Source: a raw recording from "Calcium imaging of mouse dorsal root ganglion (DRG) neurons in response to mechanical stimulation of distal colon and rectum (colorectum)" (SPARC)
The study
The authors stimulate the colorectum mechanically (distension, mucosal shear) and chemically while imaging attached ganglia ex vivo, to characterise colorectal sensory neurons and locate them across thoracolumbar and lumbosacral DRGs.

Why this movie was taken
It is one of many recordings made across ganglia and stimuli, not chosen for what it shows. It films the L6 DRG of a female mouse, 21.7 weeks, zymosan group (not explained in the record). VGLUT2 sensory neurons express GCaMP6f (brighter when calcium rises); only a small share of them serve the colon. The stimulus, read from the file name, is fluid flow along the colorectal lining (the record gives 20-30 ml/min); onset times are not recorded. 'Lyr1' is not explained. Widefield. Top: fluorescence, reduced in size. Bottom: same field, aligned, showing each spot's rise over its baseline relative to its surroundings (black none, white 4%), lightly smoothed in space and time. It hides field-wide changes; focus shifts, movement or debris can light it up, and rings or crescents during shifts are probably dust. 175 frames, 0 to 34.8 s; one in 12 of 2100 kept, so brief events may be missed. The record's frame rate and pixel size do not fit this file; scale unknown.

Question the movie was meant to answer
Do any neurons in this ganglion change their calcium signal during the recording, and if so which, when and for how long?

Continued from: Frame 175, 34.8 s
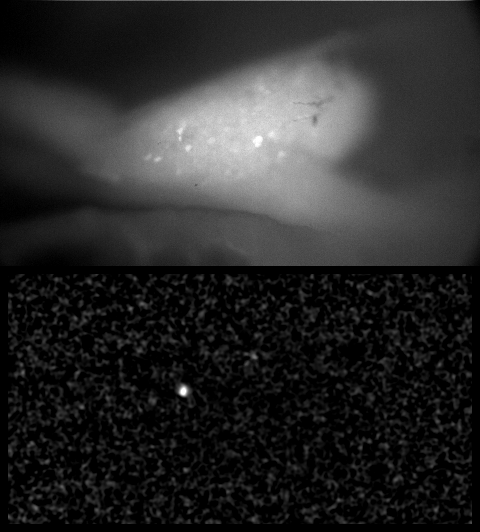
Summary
Each DRG neuron carries signals from its peripheral ending toward the spinal cord. Spikes invading its soma open voltage-gated calcium channels, so GCaMP6f reports recent firing. Six somata changed clearly here, largely at different times. Two began with raised calcium: the lower-margin cell lost it with a time constant near 1.6 s, while the middle cell held until about 2.4 s, declined until about 7.5 s, then made small transients near 8.8 and 17.5 s. Two separate cells fired in the broad end. The first rose from about 0.6, 8.8 and 11.4 s, with a slight extra rise at 13.0 s; the second rose weakly at 3 s and more strongly from 5.2 to 7.2 s. A tapering-end neuron rose from about 7.3 s and recovered slowly by about 13-14 s. A neuron in the bright cluster loaded from 12.0 s, sagged slowly until about 24 s, fell to about a third of its peak by 27.5 s, then climbed again from about 29 s to the end.

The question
Yes, these six neurons changed calcium, each compact and fixed in place. The cluster neuron is clearest and longest; the two initial cells lack visible onsets. Durations rest on the file's clock. The broad patch beside the middle neuron (5.4 to about 15 s) is probably a deep, blurred neuron, since a patch lights at the same place in other recordings of this ganglion. The far-edge patch and the spot that shifts between two places near the vessels are not secure neurons, and the band at 10.6-11.2 s belongs to a passing shadow. Flow times are unrecorded, so no response can be firmly called shear-evoked, and colonic identity is unproven.

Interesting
1. The ganglion jolts at 5.2 s, as the second broad-end neuron and the broad patch start to rise. In the other two flow recordings of this ganglion, the same two sites also light near or soon after a similar movement at about 5-6 s. Flow probably starts then and drives these cells. Confidence is moderate. The second broad-end cell also fires in a distension recording, as muscular-mucosal afferents, which answer both stimuli, would (PMC6513768). Record flow timing with a no-flow control.

2. The cluster neuron holds calcium high for about 12 s and later reloads, unlike the brief broad-end transients. GCaMP6f in DRG somata resolves single spikes up to about 4 Hz and fuses them into a raised level by 8 Hz (PMC6513768), so sustained fast firing would fit. It stays silent in three other recordings of this ganglion, two of them labelled differently and perhaps at other focal depths. Slow adaptation and intrinsic firing remain open. The duration contrast is fairly sure, its cause is not. Record its spikes during timed flow steps.

3. The first broad-end neuron already fires before the 5.2 s jolt, and in another flow recording it is active mainly before and well after the corresponding movement. It may be spontaneously active, perhaps after inflammation, or respond to something other than shear. Confidence is low. Block conduction between gut and ganglion: lidocaine on the nerve silenced inflammation-linked spontaneous firing in vivo (PMC11017743). Compare zymosan with control animals.

